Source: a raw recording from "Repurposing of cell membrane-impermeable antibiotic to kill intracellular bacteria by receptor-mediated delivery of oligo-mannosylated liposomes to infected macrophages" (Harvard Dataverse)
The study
The authors inject gentamicin-containing liposomes, with or without oligomeric mannose on their surface, into the hindbrain ventricle of zebrafish larvae and image them with labelled macrophages. Gentamicin is an antibiotic.

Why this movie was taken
It is one of seven larvae (four mannosylated, three control liposomes), filmed to compare the formulations. This is fish 7, given 1 nL of mannosylated liposomes at about 48 h post-fertilisation; no infection is described. Tg(mpeg1:Gal4-FF);Tg(UAS-E1b:nfsB.mCherry) larva, anaesthetised in agarose; head and yolk region, fluorescence stereomicroscope. Magenta: macrophages (mCherry). Green: DiD (liposomes). Both channels have haze, and the ventricle's diffuse DiD glow probably bleeds into magenta, so white alone does not prove uptake. 144 frames, 10 min apart, 0 to 23 h 50 min; frame one is 1 h 20 min (archive) or 120 min (paper) after injection. 2.58 µm per pixel. Each frame is one automatically chosen best-focus plane of 10 over 486 µm, so cells can blur, appear or vanish through focus alone. Inferred artefacts: slight shift at 5 h 20 min, blurring from about 18 h, jump and refocus at about 22 h 40 min. Contrast fixed; no bleaching correction.

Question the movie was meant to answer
How are the liposome signal and the macrophages distributed over time, and how do they relate to each other?

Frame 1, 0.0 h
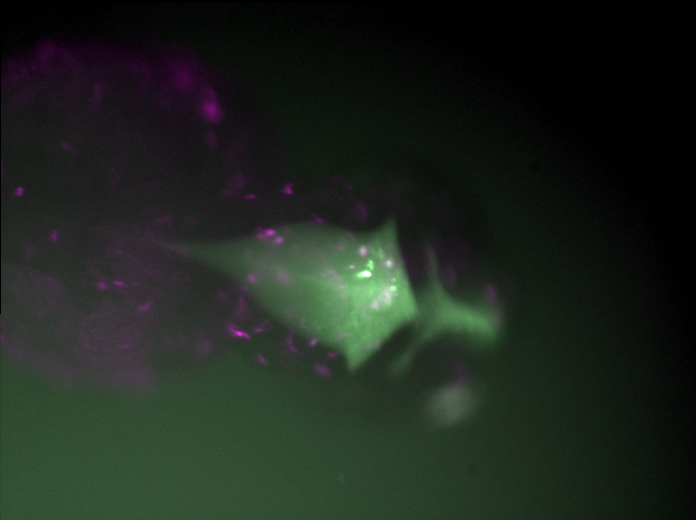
The brain ventricles of a two-day zebrafish larva form a connected, fluid-filled space lined by neuroepithelium, into which liposomes were injected one to two hours ago. Macrophages at this age derive mainly from precursors that, in other studies, arise on the yolk and spread into the head, where they engulf particles and debris. Oligomeric mannose should favour capture through lectins such as the mannose receptor, so the experiment asks whether macrophages find and concentrate the gentamicin carriers, without infection as a lure.

At present most of the DiD is still spread through the ventricular fluid. It fills the rhomboid hindbrain ventricle, tapers toward the spinal cord and extends into the forked midbrain and forebrain spaces, so the liposomes, or dye shed from them, have already moved beyond the hindbrain. Compact DiD deposits in the anterior hindbrain ventricle are probably liposome aggregates or early uptake. Rounded mCherry-positive macrophages lie close by, but a single plane cannot tell whether they are inside the ventricle or on its roof, and bleed-through prevents overlap from proving engulfment. Other macrophages, several elongated as if migrating, flank the hindbrain and are scattered over the yolk region. Macrophages are therefore already near the cargo, though injection injury could also have drawn them.

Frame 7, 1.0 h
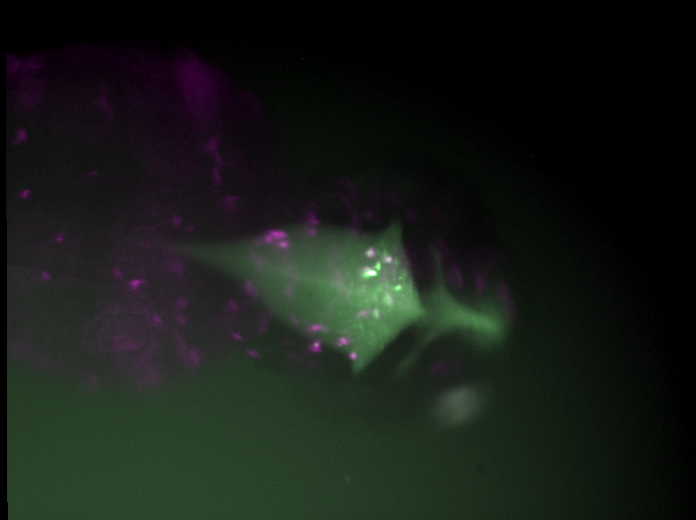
Macrophages on one flank of the hindbrain are moving forward and gathering along the edge of the ventricle, near its lateral corner. Cells that were stretched along this flank early in the hour later appear shorter and rounder at the margin. If they are the same cells, they travelled at a few micrometres per minute, a plausible speed for crawling macrophages. Most remain dominated by mCherry, but one just outside the margin shows a small pale spot with DiD by the end of the hour, possibly the first cargo taken up. The other flank shows no comparable build-up, and a small cluster at its margin has stayed put, so recruitment looks local rather than general. Leaked liposomes or the injection wound could be attracting the cells.

In the anterior ventricle, compact DiD deposits and the rounded macrophages among them persist, and more small puncta stand out. This fits liposomes aggregating or being concentrated by phagocytes that have stopped migrating, although sharper focus could also reveal existing puncta. Most DiD is still diffuse in the fluid, so any capture so far involves only a fraction of the cargo.

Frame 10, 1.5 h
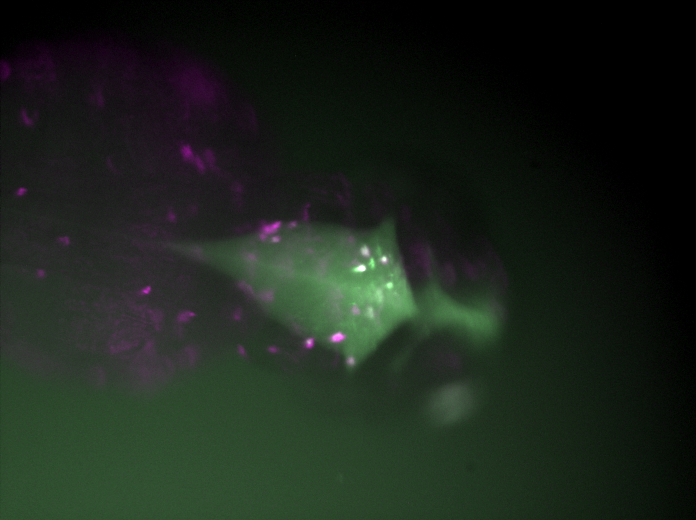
Macrophages at the lateral corner of the hindbrain ventricle are no longer simply arriving; they are probing and rearranging at its edge. Ten minutes into the interval, neighbouring cells came together and a thin mCherry-positive process reached from them toward the anterior DiD deposits. It was gone by the next frame, and the group then condensed into two compact, bright bodies, one possibly holding more than one overlapping cell. Such extension and rounding within minutes suggests actin-driven sampling of the surroundings. The cell nearest the corner now looks paler, with more DiD signal, which could be early uptake, but bleed-through or focus could do the same.

The cluster on the opposite flank keeps its place but is not idle: it stretched forward along the margin, and a small body now lies just ahead of it. Over the yolk, a pair of macrophages shifted away from the ventricle, so there is no body-wide convergence. The anterior deposits and their rounded macrophages barely moved, consistent with settled phagocytes or aggregates, while diffuse DiD still fills the ventricle.

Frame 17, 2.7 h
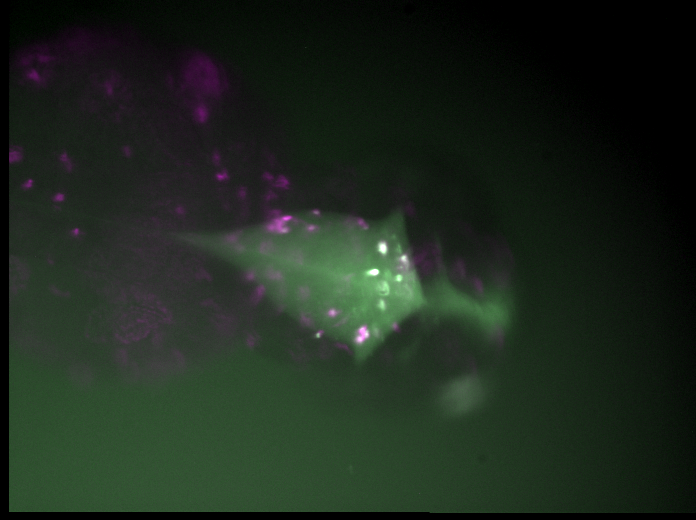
Macrophages are now collecting along both sides of the hindbrain ventricle, so my earlier view that recruitment was confined to one flank needs revising. At the lateral corner, the two compact bodies stretched into a chain along the margin by 2.0 h, then gathered at the corner into what looked like one bright mass. It now resolves into several lobes, suggesting clustered cells rather than a single large one. A small body left behind just outside the ventricle carries a DiD-rich punctum that persists over many frames. Away from the ventricular glow, this is better evidence that a macrophage took up cargo, though contact alone remains possible.

On the opposite flank, the settled cluster became branched, as if sampling its surroundings, while other macrophages appeared farther forward along the margin and behind it; focus may have revealed some of these. The anterior deposits held their positions within the ventricle but look more compact, consistent with aggregation or phagocytic concentration. Diffuse DiD still fills the fluid, so most cargo remains uncaptured.

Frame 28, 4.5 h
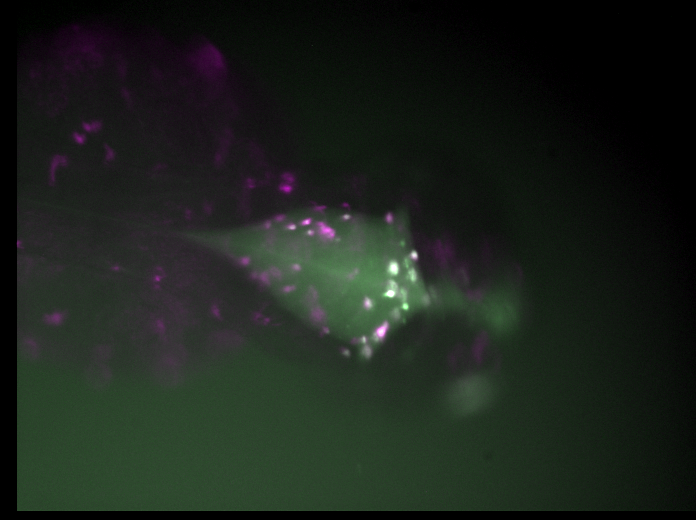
Macrophages are now spreading across the hindbrain ventricle, and more of them carry strong DiD signal as well as mCherry, so progressive uptake looks more likely; the summed DiD in compact bodies has risen by roughly 40% since 2.7 h, though sharper focus may contribute. On the flank opposite the lateral corner, the cluster stretched along the margin by 3.0 h, condensed, then moved forward and inward; by 4.5 h a row of small, pale bodies lies beside it. A macrophage near the corner crept toward the anterior deposits and paled as it went, consistent with loading. The corner mass drew out along the anterior margin while DiD-rich bodies accumulated behind it. The punctum outside the ventricle appears to have travelled toward this corner, favouring carriage by a cell.

The anterior deposits shifted together, by tens of micrometres, toward the ventricle's anterior apex. Phagocytes could be carrying them, but collective displacement could equally reflect fluid movement.

The DiD glow in the midbrain and forebrain spaces has weakened markedly, while the hindbrain glow has barely changed. Summed over a wide area, the forward signal fell by about a quarter, so defocus alone is unlikely to explain it and some dye or liposomes have probably left. In other larvae of 51–54 h, fluid moves mainly from the diencephalic ventricle into the hindbrain (PMC4915066), which could wash material back.

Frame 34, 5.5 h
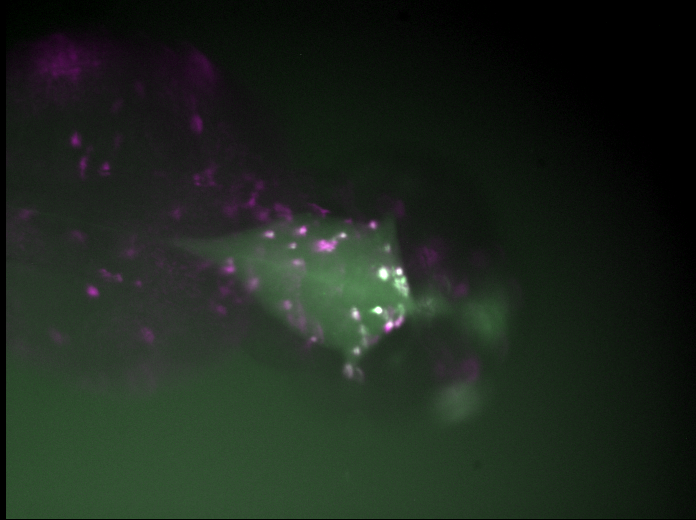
Macrophages are still converging on the concentrated cargo rather than simply lining the ventricle. The mCherry-rich body that left the lateral corner crept about 100 µm along the anterior margin, reached the apical DiD deposits by about 5.2 h, and has stayed against them since. That pace of roughly 2 µm/min fits crawling. Small DiD-rich bodies now pack along the apical wall beside it, and since about 4.7 h pale, DiD-positive bodies have also lain just beyond the apex, at the midbrain opening. Phagocytes may be gathering or handling this material, though aggregates settling there would look similar. Behind it, pale bodies form a chain from the ventricle to just beyond the lateral corner, possibly loaded cells using this edge as a route.

On the opposite flank, the large cluster stretched along the margin, then turned inward after 5.0 h and became branched. It remains mCherry-dominated within the ventricle's outline, so the diffuse glow alone does not readily explain the palest bodies, which strengthens the case for DiD association. More macrophages appear just outside this margin, through recruitment or focus. The fluid remains DiD-filled, so capture is incomplete.

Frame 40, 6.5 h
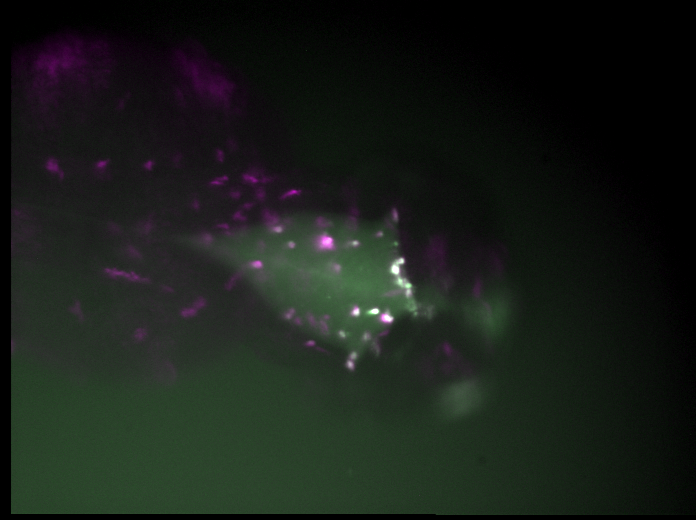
Macrophages within the hindbrain ventricle are now mostly reshaping and handling cargo in place rather than travelling far. The large cluster on the flank opposite the lateral corner spread by 5.8 h, rounded up, branched again at 6.3 h and is compact once more, yet barely moved. A smaller neighbour closed on it early and then could not be told apart, so the cells may have joined or overlapped; fusion is not shown. This cycling suggests active sampling, and a paler centre hints at DiD loading.

The mCherry-rich body at the apical wall drew inward, sent out a process at 6.3 h, then rounded against an inner DiD deposit, now paler itself. This supports contact and probably uptake. On the other side of the apex, DiD-rich bodies shifted onto the anterior wall and form a chain toward the midbrain opening, through carriage or settling.

Outside the ventricle, elongated macrophages remain mCherry-dominated, with no clear mass entry. The diffuse hindbrain DiD has begun to fade: its contrast with the neighbouring tissue, which shares any change in background haze, fell by about a tenth this hour. Dilution, leakage, uptake or bleaching could each contribute.

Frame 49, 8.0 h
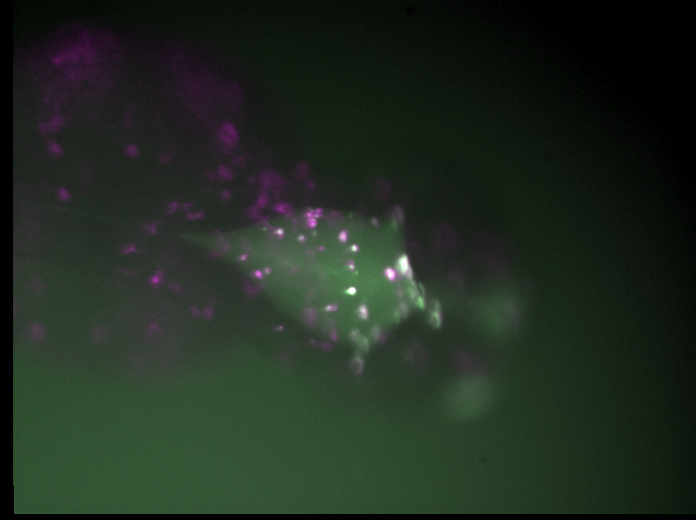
Macrophages are on the move again, and cells and cargo are redistributing within the ventricle. The large cluster on the flank opposite the lateral corner appears to have split by 7.0 h: a small pale body stayed inside, while the mCherry-rich remainder moved back and outward by about 90 µm, reached the margin by 7.7 h and now looks like several lobes. This supports several associated cells over fusion. Contact with the fluid evidently does not hold every macrophage at the cargo.

The mCherry-rich body at the inner deposit probably left it around 7.0 h, crossed to the DiD-rich anterior wall and has stayed there since. A neighbouring DiD-rich body travelled the opposite way, inward by about 100 µm. Such independent paths favour cell carriage over collective drift, although fluid currents could move aggregates. DiD-rich bodies also extend farther into the midbrain opening.

More mCherry-dominated macrophages gather outside the opposite margin, but altered focus may exaggerate this. Diffuse DiD persists, so capture remains incomplete.

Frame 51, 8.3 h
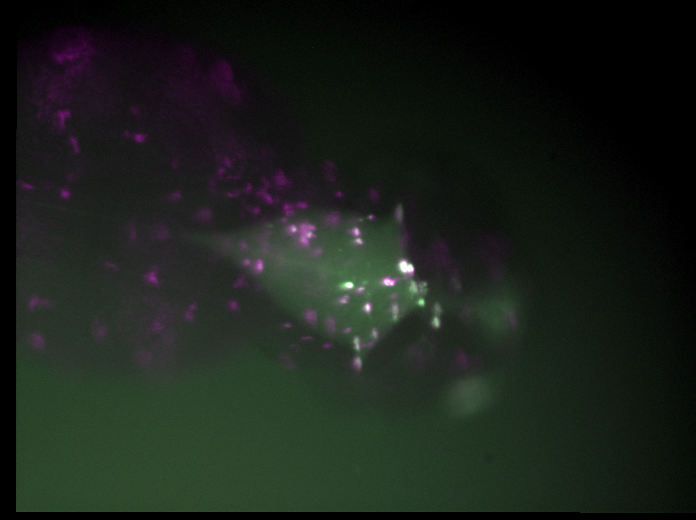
The macrophage cluster that had withdrawn to the ventricle margin opposite the lateral corner has re-entered the ventricle's outline, so its outward move was an excursion rather than a departure. It moved roughly 50 µm inward, mostly by 8.2 h, and now lies against a small pale body. The DiD-rich spots among its lobes suggest loaded cells meeting or exchanging contacts. Just outside, macrophages stretched into a curved strand leading to the cluster at 8.2 h, then separated into short bodies, as if cells were probing this entry edge. Farther forward, two pale bodies drew closer together, consistent with independent crawling.

At the anterior wall, the mCherry-rich body slipped about 25 µm toward the apex and now shows a DiD-rich centre, which favours uptake over simple adjacency. An almost purely DiD-positive punctum at the apex suggests some aggregates remain uncaptured. Sharper focus probably accounts for the newly resolved lobes in the wall deposits. Diffuse DiD persists.

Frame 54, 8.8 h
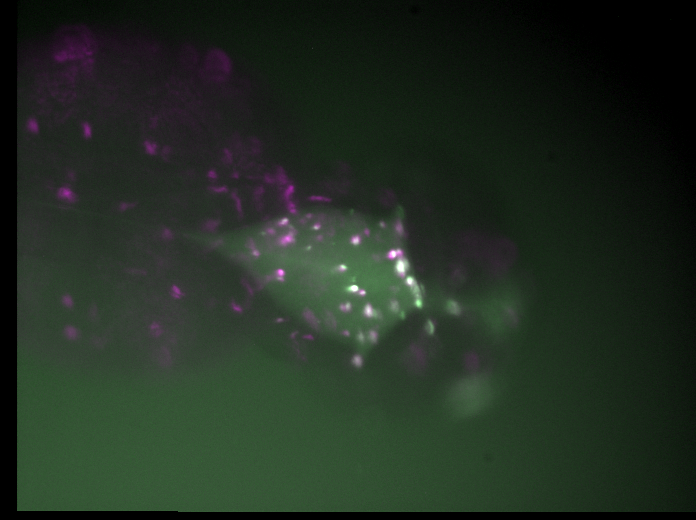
Macrophages are separating into more distinct bodies and moving independently within the ventricle. The large cluster opposite the lateral corner condensed beside the margin by 8.5 h, then loosened: a DiD-rich body now lies apart from its dimmer lobes, consistent with loosely associated loaded cells. The two pale bodies farther forward met by 8.5 h and form one compact body, through close contact or overlap; fusion is not shown. On the other flank, an mCherry-rich macrophage crept roughly 60 µm inward from the rear margin and now touches a pale spot, possible early capture.

The mCherry-rich body near the apex reversed course, moving some 70 µm back along the anterior wall, most of it in the first ten minutes (nearly 5 µm/min), to lie against the large deposit. Near the midbrain opening, two pale bodies diverged, one advancing about 40 µm and the other moving 20 µm aside, which favours cell carriage over shared drift. Outside the cluster's margin, elongated macrophages still gather, suggesting continued supply. Background haze also brightened, so raw DiD intensity cannot measure uptake here.

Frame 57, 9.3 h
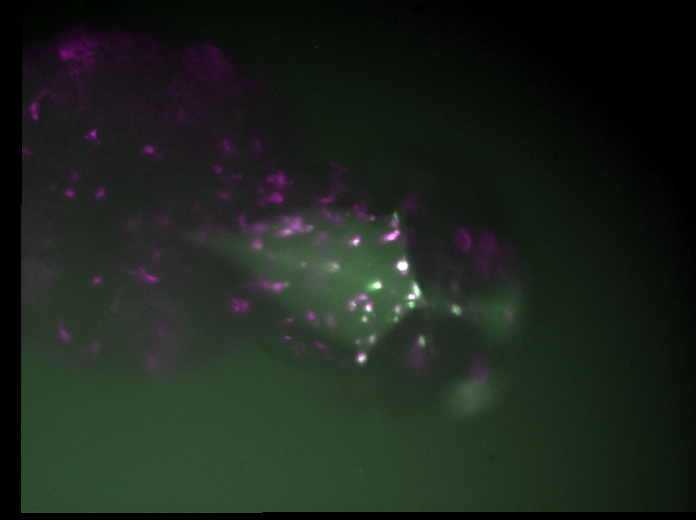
Macrophages and DiD-rich bodies are dispersing along separate paths within the ventricle, strengthening the case that cells carry cargo. The inner deposit stayed still until 9.0 h, then moved about 60 µm toward the apex at roughly 3 µm/min, while a pale body beside it shifted backward. Shared drift explains that poorly, although local fluid currents could still move free aggregates. The mCherry-rich body at the anterior wall left the large deposit and elongated as it crept toward the opposite flank. The deposit stayed behind, so prolonged contact did not end in wholesale engulfment.

The cluster on that flank condensed by 9.0 h, then spread along the margin as a chain of lobes with DiD-rich spots. The macrophage that had entered from the rear margin stretched and retreated toward it, still mCherry-dominated, which weakens my suggestion of early capture. Near the midbrain opening, one pale body moved farther away while its neighbour stayed put. Sharper focus probably explains some newly resolved anterior puncta. Diffuse DiD persists.

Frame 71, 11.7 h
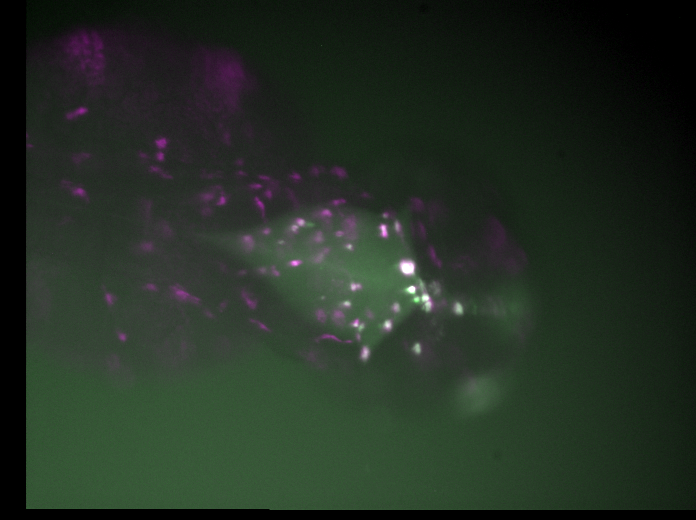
Macrophages have spread through the ventricle as individual cells, while the brightest cargo is concentrating near the anterior wall and apex. The cluster opposite the lateral corner broke up by about 10.2 h into small bodies, several with DiD-rich spots, again favouring loosely associated phagocytes over fusion.

At the anterior wall, a second bright body abutted the large deposit at 10.5 h. An mCherry-rich macrophage lay beside it at 11.3 h and is no longer separate; the deposit is now larger and strong in both signals. Macrophages are probably aggregating around or engulfing it, so my view that the cargo was simply left behind looks premature. Nearby puncta remain almost purely DiD-positive, so bleed-through alone poorly explains the mixed ones. The inner deposit drifted some 30 µm by 10.2 h, barely moved until 10.8 h, then moved roughly 80 µm toward the apex, in steps of up to 3 µm/min, consistent with carriage.

Outside, the hazy macrophage clump resolved into scattered, elongated cells, partly through focus, and a long, thin mCherry-positive body stretches along the rear margin near the lateral corner. Diffuse DiD persists, so capture remains incomplete.

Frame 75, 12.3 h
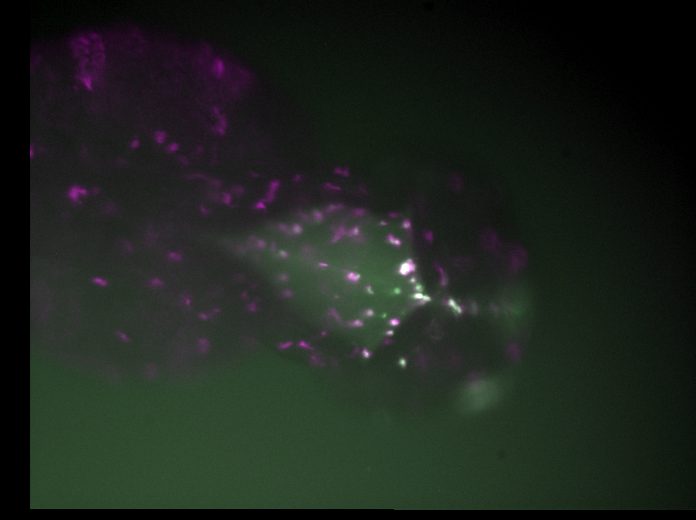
Macrophages are now patrolling the middle of the hindbrain ventricle, not just its edges. An mCherry-rich cell near the midline crept about 70 µm forward, over half of it in the first ten minutes (roughly 4 µm/min), then slowed and thinned. Ahead of it, cells briefly formed a strand reaching a DiD-rich spot at 12.0 h, then separated; one now looks compact with a pale centre, consistent with contact followed by cargo handling.

The large anterior-wall deposit stayed put but became lobed with an mCherry-rich edge, supporting macrophages clustered around it. DiD-only puncta persist nearby, so some aggregates probably remain uncaptured.

Outside the ventricle, the DiD-rich body ahead of the lateral corner moved some 50 µm backward and away from the midline, mostly after 12.0 h and at about 3 µm/min. Its pace suggests a cell exporting cargo, although its mCherry is weak. The long body on the rear margin now resolves as two short ones, perhaps two cells all along. The whole field dimmed in this interval, but against neighbouring tissue the fluid's DiD is now some 40% weaker than at the start. Less DiD therefore remains visible in the fluid, through loss, uptake or bleaching.

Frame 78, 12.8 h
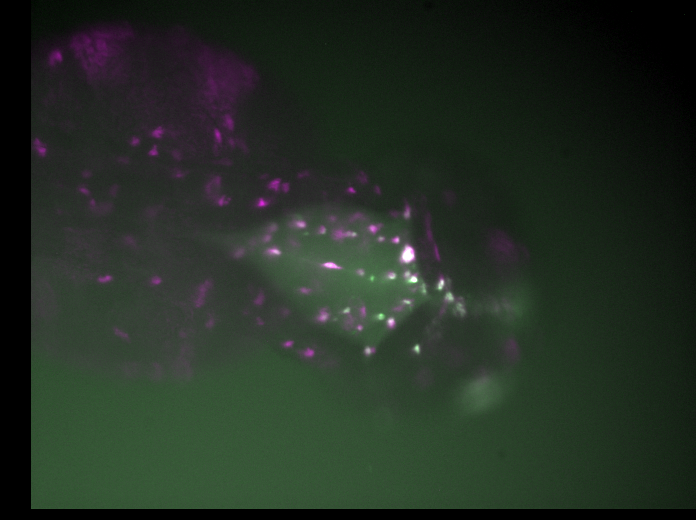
Macrophages are repositioning and dividing up the concentrated cargo rather than piling more into one place. The large anterior-wall deposit rounded up, kept its mCherry-rich edge and shifted steadily some 30–35 µm along the wall, away from the apex, at about 1 µm/min. This exceeds the slight shift of the head and suggests that clustered macrophages are hauling it. The apex itself thinned out: DiD-rich bodies packed there now lie apart, some behind it in the ventricle, others at the midbrain opening. That favours carriage by several cells, though fluid flow could move free aggregates.

Outside the ventricle, the DiD-rich body reversed course, travelling about 50 µm forward and toward the midline, back almost to where it lay at 11.7 h. A motile cell remains likely, but my suggestion of export looks premature.

The midline macrophage barely advanced at first; it sent a thin process forward, then thickened into a spindle that edged ahead. Just beyond the anterior wall, elongated mCherry-positive bodies lined up again into one long strand, as they had at 11.8 h; it is either a stretched cell or a chain, with no clear DiD. DiD-only puncta persist, so capture remains incomplete.

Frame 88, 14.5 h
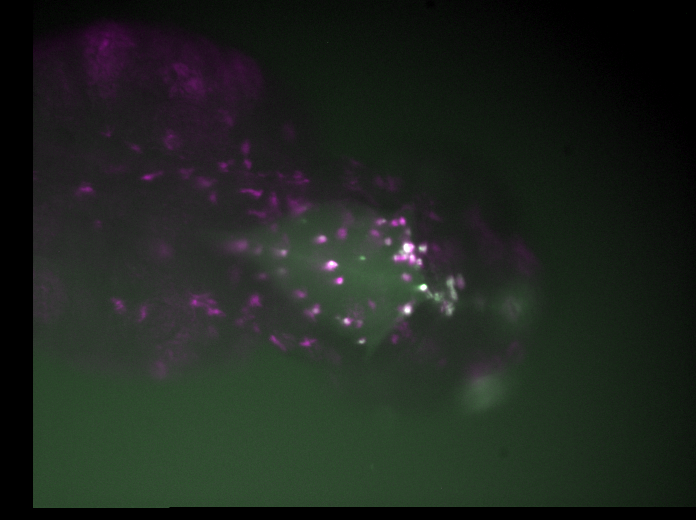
The large anterior-wall deposit is now revealing itself as a group of cells, which supports macrophages gathered around shared cargo over one giant phagocyte. It stayed compact until 13.2 h, widened by 13.7 h, then from 14.0 h loosened into a bright core surrounded by small bodies, some mCherry-dominated and others pale. With almost no net movement, the complex shows no continued hauling; probably the cells are rearranging and perhaps sharing out material, though sharper focus could help resolve them.

The midline macrophage stretched and contracted repeatedly, and by 14.2 h touched an almost purely DiD-positive punctum. By 14.5 h two bodies lie there, the larger with a pale centre, so overlapping cells may have parted; division is possible but not shown. A DiD-only punctum still lies ahead, so contact did not clearly end in uptake.

The DiD-rich body outside the ventricle probably crept toward the midbrain opening, then merged visually with the chain there. Outside the opposite margin, elongated mCherry-dominated macrophages look more numerous, through recruitment or focus.

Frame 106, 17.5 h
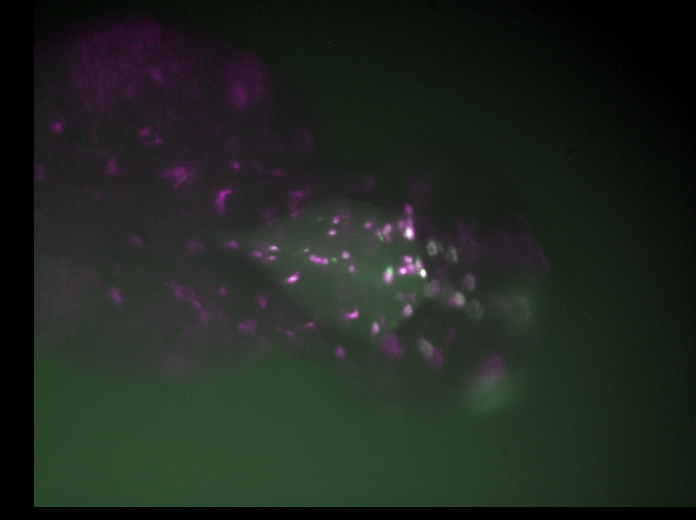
Macrophages are breaking up the concentrated cargo and spreading it more widely. The complex on the anterior wall separated into distinct bright bodies by 15.0 h. These repeatedly met and parted along the wall, and now form one group near the flank opposite the lateral corner and another near the apex. This supports several loaded cells over one giant phagocyte, although free aggregates could be mixed in.

The DiD-rich chain at the midbrain opening stayed packed until about 15.5 h, then spread apart. Separate bodies now lie up to nearly 200 µm beyond the apex and toward both flanks; their ring shapes are defocus, not membranes. In other larvae, studied at 51–54 h, fluid moves mainly backward from the diencephalic ventricle into the hindbrain (PMC4915066). If that still holds, forward scattering in several directions favours carriage by cells, but their weak mCherry and the shifting focus leave this unproven.

Midline macrophages kept gathering into short chains and separating, with DiD-only puncta still close by, so contact often leaves cargo uncaptured. Outside the opposite margin the macrophage clump has thinned, which weakens my case for steady supply, unless focus hides cells. Diffuse DiD persists, but its contrast with nearby tissue is now less than half that at the start.

